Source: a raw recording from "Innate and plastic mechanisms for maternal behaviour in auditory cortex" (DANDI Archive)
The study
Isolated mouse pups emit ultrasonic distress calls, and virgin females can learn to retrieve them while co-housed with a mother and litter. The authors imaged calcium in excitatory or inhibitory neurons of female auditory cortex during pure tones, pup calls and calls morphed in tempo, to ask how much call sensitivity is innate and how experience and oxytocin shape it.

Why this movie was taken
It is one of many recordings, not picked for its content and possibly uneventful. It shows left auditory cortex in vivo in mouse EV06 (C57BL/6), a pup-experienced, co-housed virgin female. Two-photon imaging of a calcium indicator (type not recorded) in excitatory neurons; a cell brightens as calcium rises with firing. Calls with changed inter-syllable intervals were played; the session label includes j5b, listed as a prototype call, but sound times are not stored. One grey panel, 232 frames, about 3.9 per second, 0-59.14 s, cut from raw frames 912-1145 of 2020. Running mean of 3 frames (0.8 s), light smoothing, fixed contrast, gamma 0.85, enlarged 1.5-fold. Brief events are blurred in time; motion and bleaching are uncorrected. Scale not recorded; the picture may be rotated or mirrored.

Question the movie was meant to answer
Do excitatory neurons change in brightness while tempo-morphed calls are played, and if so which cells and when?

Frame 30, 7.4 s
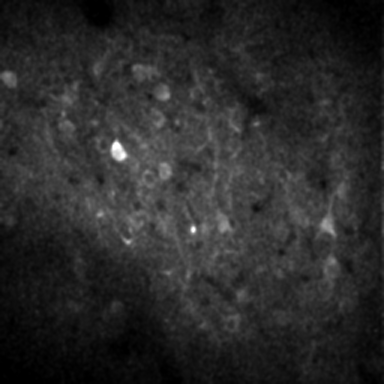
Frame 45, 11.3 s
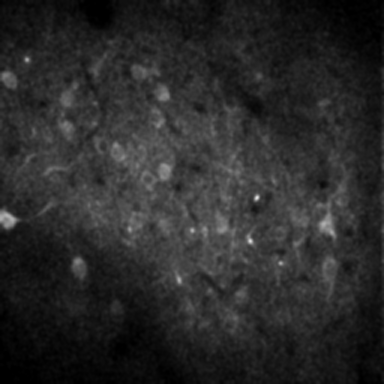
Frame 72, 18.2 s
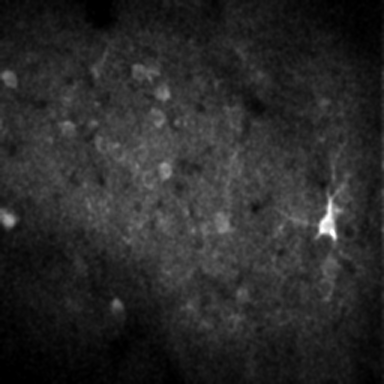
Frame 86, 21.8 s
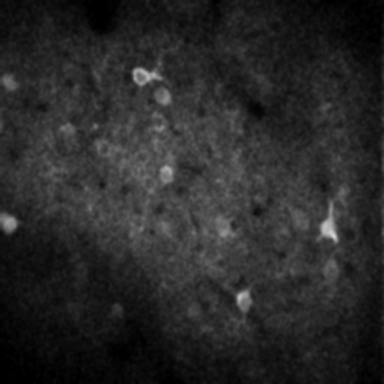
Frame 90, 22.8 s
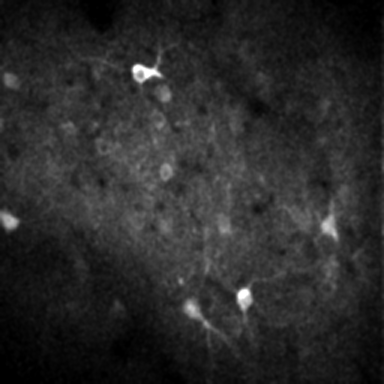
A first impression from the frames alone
One excitatory neuron starts an event about every 10.3 s, six times running, with very variable size. Frames: the soma rises near 2, 12, 22.5, 32.8, 42.6 and 53 s. The first event is weak; those at 33.5, 44.8 and 54 s are strong with long bright processes. Most other somata keep no such beat. Earlier notes report the same beat, and phase in a 40-frame cycle, in another recording of this field. Inference: a recurring input, most simply sound on a fixed schedule, sets the timing. The varying amplitude could then carry tempo preference, adaptation or cortical state. A fixed clock with graded gain is the closest thing here to an answer to the study's question.

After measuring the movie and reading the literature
One auditory neuron fires on the trial clock
In all 11 complete cycles measured across two recordings, one neuron in the hearing cortex of a pup-experienced mouse brightened at the same point of a 40-frame (10.24 s) cycle with very variable size, as expected if it answers each played pup call, although sound times are not stored.

The test that would settle the cause, matching the events to logged sounds, cannot be run because sound times and tempo order are not stored. What follows is timing evidence from one cell in one mouse.

A pear-shaped neuron with a long tapering process, just below the bright neuropil, lights up in 6 of 6 cycles of this minute. The rises fall on raw frames 920 to 1120 in steps of 40, within about one frame, and range from 732 to 3762 units. The two largest are clipped by saturation.

A beat chosen by eye among many active cells proves little, so the phase was fixed from this movie and tested in a separate recording of the same field, rec_15980469. The neuron rose there in 5 of 5 complete trials at multiples of 40 frames (p=5e-5), with one clear event off the grid. Keeping the same absolute phase across two files is what an external trial clock gives. The running mean and the excerpting could not make this agreement, since the clips start at unrelated frames. File lengths are each a multiple of 40 plus 20. Counting all regions at every phase, locking concentrates within 0-3 frames of the grid in both EV06 tempo files and in another mouse, EV38.

Evidence against a simple rule: in the third EV06 recording, with other calls, locking is mixed and not significant once phase choice is allowed for (p=0.45). EV17 and the naive mouse show none. The neuropil has no step at the grid, and very few cells share the lock (4 of 67 regions here).

The signal belongs to the cell: its process covaries with the soma, the surround barely changes, and motion does not follow amplitude.

The likely explanation is ordinary: the neuron answers a call played once per 10.24 s trial. Fifty trials would fit five tempos by ten repeats, which is inference. A startle or click at trial start cannot be excluded.

The first reader's further idea, a fixed clock with graded gain carrying tempo preference, adaptation or state, is untested. Amplitude does not follow a cyclic order of five or six stimuli, nor the level before onset, but eleven trials give little power. It does not steadily decline.

Call-evoked responses over a range of tempos are what the abstract reports. The nearest paper opened plots single-trial calcium responses to ten repeats of vocal syllables; responses to tempo-changed calls and large variability are also in print. The source paper could not be read. What is left is practical: a likely trial grid at multiples of 40 raw frames, supported in 3 of 6 movies.

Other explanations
Intrinsic 10 s oscillator: must be 40 frames long and keep absolute phase across two files; about 2%. Startle, movement or a mechanical click at trial start: not separable without logs; motion not clearly raised at onset (0.83 vs 0.63 px in window by one measure; no consistent rise by another); about 8-10%. Motion, focus, saturation or neuropil contamination: argued against by process covariation, quiet surround and static neighbour; <2%. Chance pick among active cells: argued against by replication at a phase fixed beforehand and the phase-shift control; <1%. Processing: a 3-frame running mean and 1.5-fold enlargement cannot create a 40-frame beat; excerpting sets the frame offset but both excerpts start at unrelated phases (raw 912 and 1210) and agree only in raw-frame count. Smoothing limits onset timing to about 1 frame; clipping lowers the largest amplitudes. For amplitude: tempo tuning, state or random gain, adaptation; no steady decline over trials in either clip, others open.

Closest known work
Nearest opened: PMC11538960, mouse auditory cortex two-photon, 10 presentations per vocal syllable with single-trial traces plotted, responsiveness method taken from Schiavo et al. 2020; differs in age and call type. PMC7677212 (source; tried, not readable): by its abstract, excitatory call responses generalize across tempo. PMC4073926 (opened): reliable, selective rat A1 responses to ultrasonic calls, weaker for tempo-changed ones; spikes, rats. PMC9534770 (opened): large variability noted in many neurons' responses to sounds. PMC8387235 (opened): single-trial call response in virgin auditory cortex correlates with PVN activity (r=0.5); photometry. PMC13431271, PMC13321355 (opened): nothing closer in the passages read. Left as new: nothing biological; only a likely 40-frame trial grid recovered from the frames.

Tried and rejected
Could not be run: alignment to sound times, sorting by tempo, fold of the full 2020 frames (only excerpts available). Cyclic stimulus order mod 5 and 6: no significant effect in 11 trials. Pre-onset neuropil and fluorescence as predictors: none. Motion as cause: slightly larger in window by whole-frame measure, not consistent in a separate region. Field-wide lock pooled over all regions: weak or absent, ratio 1.16 main, 0.88 in rec_15980469, 1.06, 0.93, 1.03, 1.03 elsewhere. Neuropil fold: no step at phase 0. Phase-shift control: locking regions concentrate at the grid in main, rec_15980469 and EV38, not in EV17 or NV60; rec_15980468 at most 2 of 53.

